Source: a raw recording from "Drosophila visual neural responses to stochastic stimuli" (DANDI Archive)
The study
The authors image neurons of the motion-detection circuit in the optic lobe of living fruit flies viewing visual stimuli, and alter ion channel expression in single cell types to ask how the timing of inputs sets the speed tuning of motion detection. Tm3 neurons are excitatory medulla inputs to the direction-selective, light-edge T4 cells.

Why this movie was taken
It is one recording of many, from a female control fly with no manipulation listed (Tm3_GC6f). Tm3 neurons express GCaMP6f, which brightens as calcium rises. Single two-photon fluorescence panel, 930 nm excitation, shown in grey. The clip covers 0 to 59.69 s in 195 frames, each an average of 4 raw frames (about 0.31 s per frame at the stated 13 Hz; the series header's 3 Hz is taken as an error), so faster changes are blurred. It is an excerpt (raw frames 9165-9944 of 10105) with fixed contrast, gamma 0.9 and 1 px smoothing. Frames appear already motion-corrected, which can leave black margins and jumps; bleaching is not corrected. Horizontal stripes or uniform flicker are probably stray stimulus light. The stimulus during this clip, scale and orientation are not recorded. The clip was not chosen for its content and may be uneventful.

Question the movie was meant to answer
How does calcium in Tm3 neurons vary over time during a visual-stimulus session in an unmanipulated fly?

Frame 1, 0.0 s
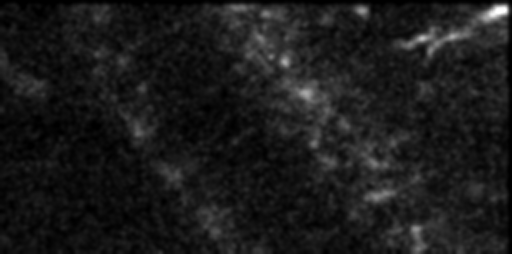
Tm3 neurons carry news of local brightening through the fly's medulla, and this frame shows their GCaMP6f signal spread unevenly among their branches. In other work, photoreceptors drive L1 lamina cells, which hyperpolarize when light increases. L1 then releases less glutamate, and Tm3 calcium rises; this ON response needs both the glutamate-gated chloride channel GluClα and the GABA receptor Rdl, so lifting L1's inhibition is probably only part of it [PMC6845231]. Calcium enters Tm3 probably through voltage-gated channels and triggers acetylcholine release onto T4 dendrites in medulla layer 10, where Tm3 supplies about 16% of T4's input synapses [PMC5435463]. T4 compares this excitation with differently timed neighbouring inputs to extract motion direction, so the speed of Tm3's rise and decay matters. Tm3 receives input in layers M1 and M5, gives output in M9/10 [PMC6845231], and sends its axon on to the lobula.

Here GCaMP6f picks out roughly parallel, patchy bands separated by dim tissue, probably arbors of many columnar Tm3 cells stacked by layer. The band with the clearest puncta has one compact bright spot and a broader patch nearby, possibly boutons or branch clusters. A much brighter forked process lies outside it; whether it belongs to Tm3 is uncertain. Brightness mixes calcium with indicator amount and focus, so one frame cannot separate active from merely well-labelled terminals. The coming minute tests whether calcium fluctuates, and whether columns do so together.

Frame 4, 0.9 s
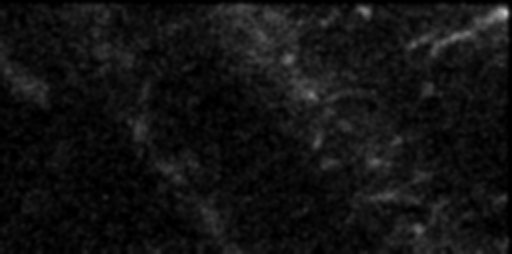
Tm3 arbors lose roughly a third of their signal between 0.3 and 0.9 s, a pace GCaMP6f can follow, so Tm3 terminals repolarizing and closing their calcium channels could account for much of it. The main band, the dimmer band and the forked process all dim, by about a quarter to two fifths, while the outermost far-side patch barely changes, so a drop in illumination does not fit. The forked process dimming along with the arbors suggests it may be a neurite of the same responding cells.

A small shift in focus is probably mixed in. As the broad patch dims, a thin curved neurite comes into view beside it, and a short bar-like branch farther along the band becomes a longer, thinner line. Falling calcium alone would not reveal a new neurite. A return to the earlier brightness in the same branches would be stronger evidence of calcium dynamics.

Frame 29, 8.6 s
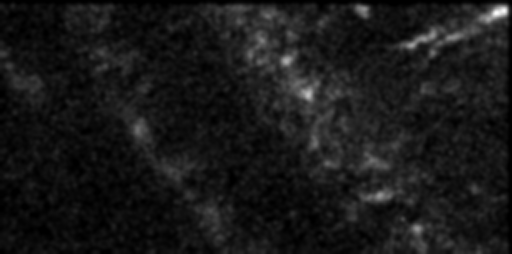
Tm3 arbors drop together at 3.1 s, stay low for more than four seconds, then regain their signal between 7.7 and 8.6 s, most likely because calcium again enters many columns at once. Before the drop the signal swings: both bands and the forked process have recovered in place by 1.5 s, which favours calcium in the dip at 0.9 s too, and they peak again at 2.8 s. After the flat low stretch the main band nearly doubles in 0.9 s, and the dimmer band and forked process more than double, with the compact spot and broad patch where they were. A sudden fall, a level floor and a uniform return fit a drive switching off and on better than slow focus drift.

Horizontal striping of the background, probably stray stimulus light, strengthens during the low stretch and weakens as the arbors brighten. If so, the display changed state when Tm3 did. A stimulus shared across the visual field could act through L1 in many columns, but which pattern was shown is unknown. Fine neurites still change outline between frames, so small focus changes add to the swings.

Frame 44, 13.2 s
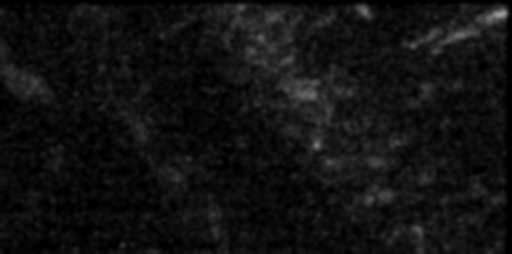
Tm3 arbors hold their raised signal for about four seconds, then lose it between 12.6 and 13.2 s, probably because a shared drive switches off. From 8.6 to 12.6 s both bands fluctuate together around a high level, with the compact spot, broad patch and bar-like branch in place. In other work, Tm3 calcium responds only transiently to a 5 s light step [PMC6845231], so a plateau this long would need repeated brightening, perhaps from a flickering or moving pattern, to keep reopening its calcium channels.

The main band then loses about two fifths of its signal and the dimmer band and forked process about half, which fits channels closing and GCaMP6f decaying. The outermost far-side patch barely changes, so a uniform drop in illumination does not fit. The background striping returns as the arbors fade, as in the previous low stretch, which suggests the display changed at the same time. The broad patch also loses its bright core and the bar breaks into two blobs, so a slight depth change may contribute, but it need not explain the whole loss.

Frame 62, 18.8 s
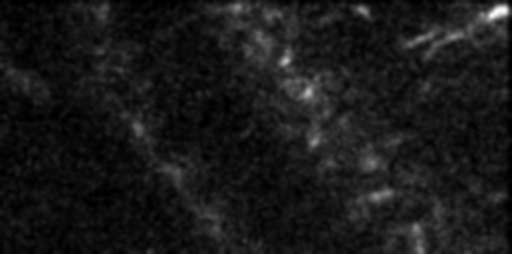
Tm3 arbors stay at a low, level signal for about four seconds, then brighten in two steps in both bands, as expected if a shared drive returns. The signal is lowest at 17.5 s, when even the outermost far-side patch is faint. At 17.8 s both bands and the forked process jump within one 0.3 s step, fast enough for calcium entering Tm3 terminals. They hold there until 18.5 s, then climb again at 18.8 s, when the compact spot and broad patch are bright in place, another punctum stands out beside the broad patch, and the dimmer band resolves into a nearly continuous strand.

This rise starts about ten seconds after the previous one, and the background striping weakens with it, as it did near 8 s. Both points favour a repeating stimulus that depolarizes many columns at once. The forked process brightens in step with the bands, so it is probably a Tm3 neurite too. Focus may add a little: the two blobs at 13.2 s are a single bar again.

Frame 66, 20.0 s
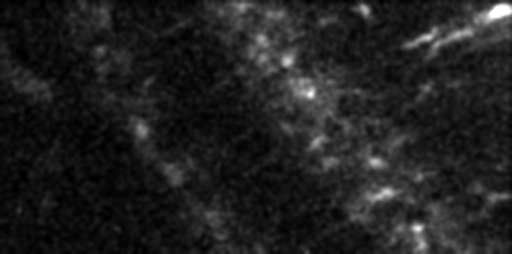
Tm3 arbors keep gaining signal over 1.2 s, to the highest level so far, as if the renewed drive were still adding calcium. The main punctate band and the forked process both rise by a little under half. The dimmer band gains less, and its strand separates into clusters. The broad patch, the punctum farther along and the bar-like branch brighten in place, while the outermost far-side patch recovers more modestly. Unequal gains could mean that calcium entry differs between arbors, or that a small depth change favours the main band.

Faint, thin neurites show in the dark gap between the bands, running roughly across it. Tm3's main neurite runs perpendicular to the medulla layers and links its arbors, so these are probably connecting segments. They support reading the bands as two layers of the same columnar cells. Another recording from this fly shows similar bands, with neurites continuing beyond the broader one to a further row of arbors and large, bright, probably cell-body profiles. That would make the forked process side distal, the main band probably the M5 arbors, and the dimmer band the M9/10 output arbors that contact T4.

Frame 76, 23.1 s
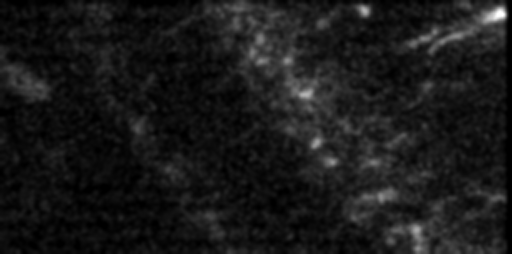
Tm3 arbors dip, recover, then lose signal sharply after 22.8 s, about five seconds after this rise began, probably as the shared drive ends. The dip reaches its low at 21.2 s and reverses by 21.5 s in a single step. Both bands, the compact spot, the broad patch and the forked process take part in place, so Tm3 terminals closing and reopening their calcium channels on a shared input is a good explanation.

Between 22.8 and 23.1 s the dimmer band and compact spot lose about a third of their signal, and the main band and forked process about a quarter, a pace GCaMP6f can follow. Background striping strengthens at the same moment, as at the loss near 13 s. Two small puncta in the main band and the outermost far-side patch hold their brightness at first, so illumination does not explain the drop. The widened motion-correction margin shows a brief sideways shift, and the bar lengthens, so tissue movement adds to the change.

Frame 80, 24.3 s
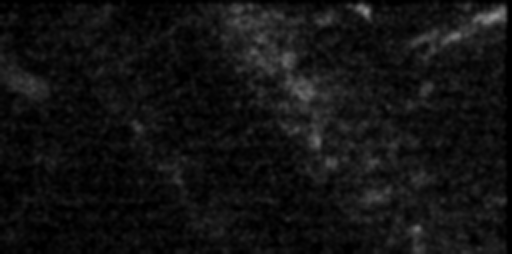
Tm3 arbors keep losing signal over about a second, as expected while calcium is cleared and GCaMP6f decays after a shared drive ends. The forked process fades with them, and the background striping stays strong. The two small puncta that were prominent at 23.1 s fade more gradually and remain visible, while the outermost far-side patch loses signal unevenly.

The decline is steepest at the end of the main band with the bar-like branch, which loses about half its signal, while the other end keeps a diffuse glow. Because neighbouring columns sample neighbouring parts of visual space, Tm3 cells in some columns may have repolarized earlier or more fully. A tilted focal plane could give the same gradient, and the bar thinning to a faint smear suggests that some focus is lost there. The main band stays above the floor it reached in the two earlier low stretches, so some calcium signal may persist.

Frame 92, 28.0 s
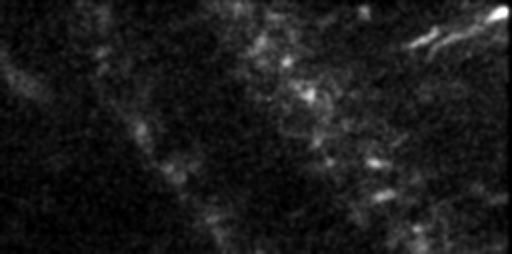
Tm3 arbors stay low, with small shared flickers, until 27.7 s, then brighten across both bands within a single 0.3 s step, the sharpest onset so far and fast enough for GCaMP6f reporting calcium entry. The main band and forked process nearly double, and the dimmer band, compact spot and broad patch more than double, in place. Two short bright segments stand out farther along the main band. Many Tm3 columns depolarizing together on a shared stimulus would do this. Two small puncta gain less, and the outermost far-side patch gains only about a quarter, so stray light does not explain the rise.

Rises now begin near 7.7, 17.5 and 27.7 s, about ten seconds apart, each as the background striping weakens. Other control recordings from this study, one from the same fly and two from other flies, also alternate about five seconds high and five seconds low. That points to a repeating stimulus rather than the fly's own movement as the source of the rhythm. Refocusing may still sharpen some neurites as they brighten.

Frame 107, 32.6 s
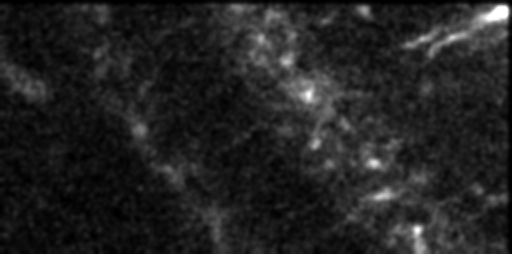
Tm3 arbors hold a raised signal in both bands through this interval, with rapid shared swings, so a drive that began near 28 s is probably still active. Dips at 29.5 and 31.1 s and peaks at 30.2, 31.4 and 32.6 s appear together in the main band, dimmer band and forked process. Most reverse within one or two 0.3 s steps, as GCaMP6f could follow if Tm3 calcium channels were repeatedly opening and closing. If the two bands are layers of the same Tm3 cells, this is what a depolarization spreading through the whole cell would produce.

The final peak lifts the compact spot, broad patch, bar-like branch and dimmer band at once. The background striping remains weak, in keeping with the display still being in its active state. Small tissue movements contribute: the forked process is displaced and the broad patch has a diffuse halo at 30.2 s, and a thin neurite joins the broad patch to a nearby punctum at 32.6 s.

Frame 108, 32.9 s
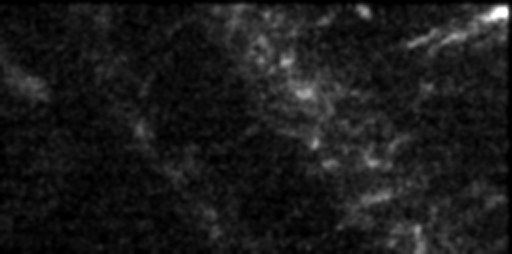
Tm3 arbors lose signal within one 0.3 s step in both bands, probably the start of the shared drive ending about five seconds after it began. The main band falls by a quarter, which only brings it back from a brief peak to its earlier plateau level. The dimmer band loses almost two fifths and is already below its recent level. The forked process and the outermost far-side patch also fall, by about a quarter and a fifth. The speed is possible for GCaMP6f after Tm3 calcium channels close.

A shift through focus is probably mixed in. The broad patch loses its bright core, the bar-like branch spreads into a longer, fainter streak, a curved neurite appears beside one fading punctum, and the neurite joining the broad patch to its neighbour changes course. Another small punctum and the small patch near the main band hold their brightness, so a uniform loss of light does not fit. One step cannot separate the two causes.

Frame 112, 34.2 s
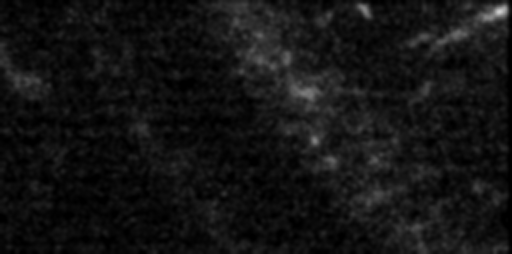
Tm3 arbors decay to a low level over about a second in both bands and the forked process, most likely because a shared drive has ended and calcium is being cleared. The background striping strengthens again, as in the earlier low stretches near 3 to 7, 13 to 17 and 23 to 27 s, so the display probably changed state.

The decline is staged. The dimmer band is nearly at its floor by 33.2 s, while the broad patch keeps a bright core until 33.5 s and is diffuse by 33.8 s. Thin output arbors may clear calcium faster than larger branches, or columns may lose their visual drive at slightly different times. Small focus changes also contribute: the curved neurite disappears and the bar-like branch ends as a smear. One small punctum between the broad patch and the bar stays compact and in place, and it also gained less than its neighbours at 28.0 s, so it may be a strongly labelled branch with a small calcium response.

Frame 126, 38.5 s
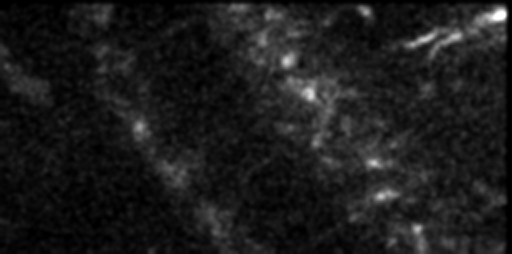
Tm3 arbors in both bands brighten together between 37.8 and 38.5 s, and calcium entering many columns is the best explanation. They stay weak until 37.8 s, apart from a small, brief gain near 35.7 s that showed a neurite joining the broad patch to a small punctum. Then the main band doubles, and the dimmer band, compact spot and forked process slightly more than double, in place. The tissue keeps its sideways position through the rise, and the outermost far-side patch hardly gains, so neither lateral movement nor stray light accounts for it. The small punctum gains too.

Rises now begin near 7.7, 17.5, 27.7 and 37.8 s, each after four to five seconds of low signal, and the background striping again weakens with the rise. A stimulus that comes back about every ten seconds would act on L1 and its partners across many columns, release Tm3 from inhibition and open its calcium channels in both layers. Its exact pattern is unknown.

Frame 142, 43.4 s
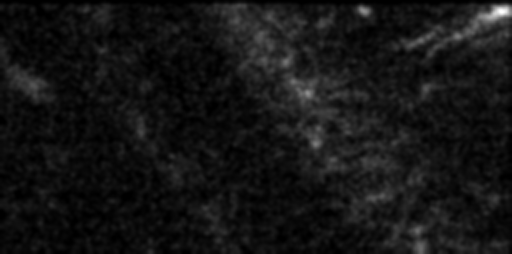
Tm3 arbors hold a raised signal for about four and a half seconds, then lose it in one step between 43.1 and 43.4 s, most likely as the shared visual drive ends. Until 43.1 s the compact spot, broad patch, dimmer band and forked process fluctuate together around a high level. Then the main band and forked process lose about a third of their signal and the dimmer band two fifths, the bar-like branch blurs, and the background striping strengthens at the same time.

Because Tm3 responds only transiently to a sustained light step in other work [PMC6845231], repeated brightening would have to keep reopening its channels, and single responses could blur together here. Losses begin near 12.6, 22.8, 32.6 and 43.1 s, about ten seconds apart, as a repeating stimulus predicts.

The outermost patch gains during the plateau, peaks near 42.5 s, and is already weakening at 43.4 s. It follows the arbors in the same direction, more slowly and more weakly, so it may be a larger, slower compartment, such as a cell body or thick axon. An opposite response is unlikely.

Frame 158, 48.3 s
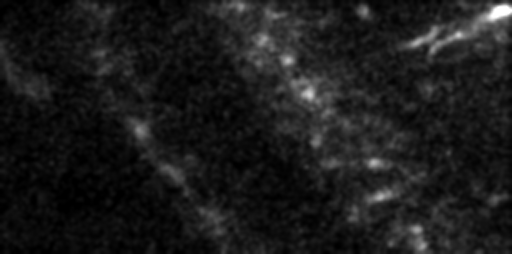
Tm3 arbors decay to a flat, low signal by about 44 s, hold it for more than three seconds, and brighten together between 47.4 and 48.3 s, so many columns are probably being depolarized by the next stimulus period. This fifth rise comes about ten seconds after the one at 37.8 s. The main band nearly doubles, the dimmer band doubles and becomes a strand again, and the forked process more than doubles, most of it between 47.7 and 48.0 s. The compact spot and broad patch are faintly visible in place just before they brighten. The background striping weakens as they do, so the display probably changed state with them.

The forked process has nearly the same outline at 47.4 s and follows the bands at every rise and fall so far, so it is probably a Tm3 neurite whose own calcium changes. The outermost patch gains little, which argues against stray light. Focus still varies a little: at 45.8 s the bar-like branch and a small punctum sharpen, then fade by 46.8 s without a matching gain in the dimmer band.

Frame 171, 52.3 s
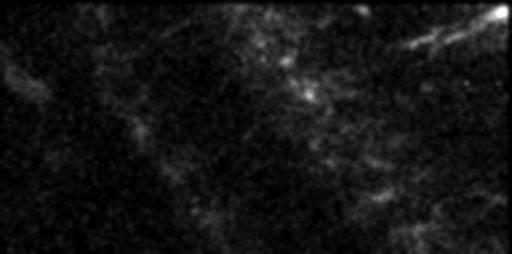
Tm3 arbors keep a raised, fluctuating signal for about four seconds after the fifth rise, as expected while a repeating drive keeps reopening their calcium channels. The main band dips at 50.5 s, recovers partly, sags again to 51.4 s and rebounds at 51.7 s. The dimmer band and forked process share these swings. At 52.3 s all of them dip again, by about a quarter, with the compact spot and broad patch dimming in place.

This last dip comes before a stimulus period of about five seconds should end, and the background striping has not returned. It may therefore be another fluctuation like those earlier in the plateau rather than the end of the drive. The outermost patch wavers without a steady gain. Some branch changes remain: a curved neurite resembling the one at 32.9 s sharpens beside a punctum by 51.7 s, then fades, so small depth changes contribute.

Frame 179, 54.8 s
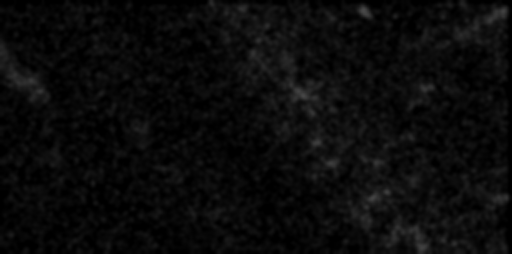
Tm3 arbors rebound at 52.9 s, then lose their signal by 53.5 s, so the fifth active period ends here, about five seconds after it began. The rebound lifts both bands and the forked process back near plateau level, though a brighter background adds part of it. Then the dimmer band loses almost half its signal, and the compact spot and forked process more than half, within 0.6 s. That pace fits Tm3 calcium channels closing and GCaMP6f decaying. The loss falls about ten seconds after the one near 43 s, as the cycle predicts.

This low stretch differs from the earlier ones. From 52.9 to 54.5 s the background is raised evenly, probably by stray light from the display, and at 54.8 s it drops abruptly, so the stimulus probably changed or a block of it ended. Tissue movement is mixed in: the forked process smears, and a small punctum and the branches at the main band's end stay visible longer than their neighbours, while the outermost patch persists.

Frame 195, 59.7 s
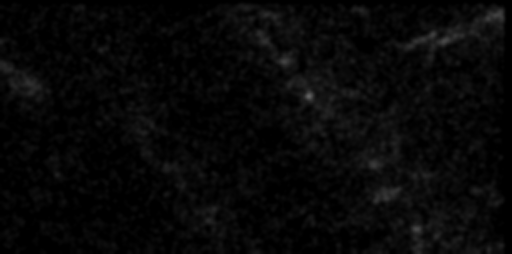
Tm3 arbors brighten briefly and weakly here, then fade, without entering another five-second active period. The tissue first settles at a different depth: by 55.1 s the forked process has gone from a smear to sharp prongs, and a small patch and two small puncta near the main band are nearly gone and stay so. Both bands and the forked process then brighten from 55.7 s, with the compact spot, broad patch and prongs in place. The main band peaks near 56 s, the dimmer band is brightest at 56.9 s, and all fall by 57.2 s. Many columns briefly opening their calcium channels would fit, but the main band reaches well under half its earlier plateau, and focus may still be changing. The outermost patch gains little.

The background stays at its lowest level of the clip and the striping has vanished, so the display has probably gone dark or stopped. Had the ten-second cycle continued, arbors should have risen near 58 s and stayed high. Only a weak rebound near 58.5 s appears, and the signal is low at 59.7 s. The rhythm ending together with the stray light supports a visual origin for the earlier cycles, though the lasting depth change also lowers the signal.

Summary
Tm3 neurons tell T4 cells about local brightening. In other work, light hyperpolarizes L1 and less glutamate is released; with GluClα and GABA receptors both needed, Tm3 calcium rises [PMC6845231] and acetylcholine is released. Here GCaMP6f marks two patchy bands joined by thin parallel neurites, probably the M5 and M9/10 arbors of many Tm3 columns, with a forked process, probably also Tm3, on the distal side.

The arbors alternated between about five seconds high and five seconds low. Rises began near 7.7, 17.5, 27.7, 37.8 and 47.4 s, and falls near 2.8, 12.6, 22.8, 32.6, 43.1 and 52.9 s. The clip opens in the last seconds of an earlier high period. Signal in both bands and the forked process was about 1.8 to 2.2 times higher in high periods, and nearly the same branches were visible in both states. After 55 s stray light disappeared, the imaged depth changed, and only a weak, brief rise near 56 to 57 s followed. The likeliest cause is a repeating visual stimulus driving many columns together, with small focus changes altering fine branches on top.

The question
The movie answers in part. Tm3 calcium most probably varied in a ten-second cycle shared across columns and layers, with faster fluctuations inside each high period that both bands and the forked process also shared. Three lines of evidence support a stimulus. Background striping, probably stray stimulus light, was about 2.4 times stronger when the arbors were low. Three other control recordings, one from the same fly, cycle at the same pace. The cycle stopped when the stray light did. The clearest single event is the rise from 37.8 to 38.5 s, when branches brightened in place without sideways movement. Absolute calcium, response speed and the kind of stimulus cannot be read, because the stimulus is unrecorded, focus shifts, and frames average 0.31 s.

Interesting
1. The high state lasts about five seconds, yet Tm3 responds only transiently to a 5 s light step in other work [PMC6845231]. A flickering or otherwise changing pattern could keep renewing the response. Fairly sure of the cycle, unsure of the pattern. Test: align with stimulus logs, and compare steady steps with flicker at the full 13 Hz.

2. The outermost far-side patch follows the arbors about half a second late and gains only about a quarter. It could be a cell body or thick axon with slow calcium, or an out-of-focus neurite. Low confidence in its identity. Test: trace sparsely labelled cells, and image volumes with a calcium-insensitive red marker.

3. Both bands share even the fast fluctuations, and the dimmer, probably M9/10 band tends to fall slightly earlier. If both belong to the same cells, signals spread through the whole neuron and output arbors may clear calcium faster. Common movement could also couple the bands. Low confidence in the timing difference. Test: image both layers of single Tm3 cells at higher speed, with voltage and calcium indicators and a red marker.

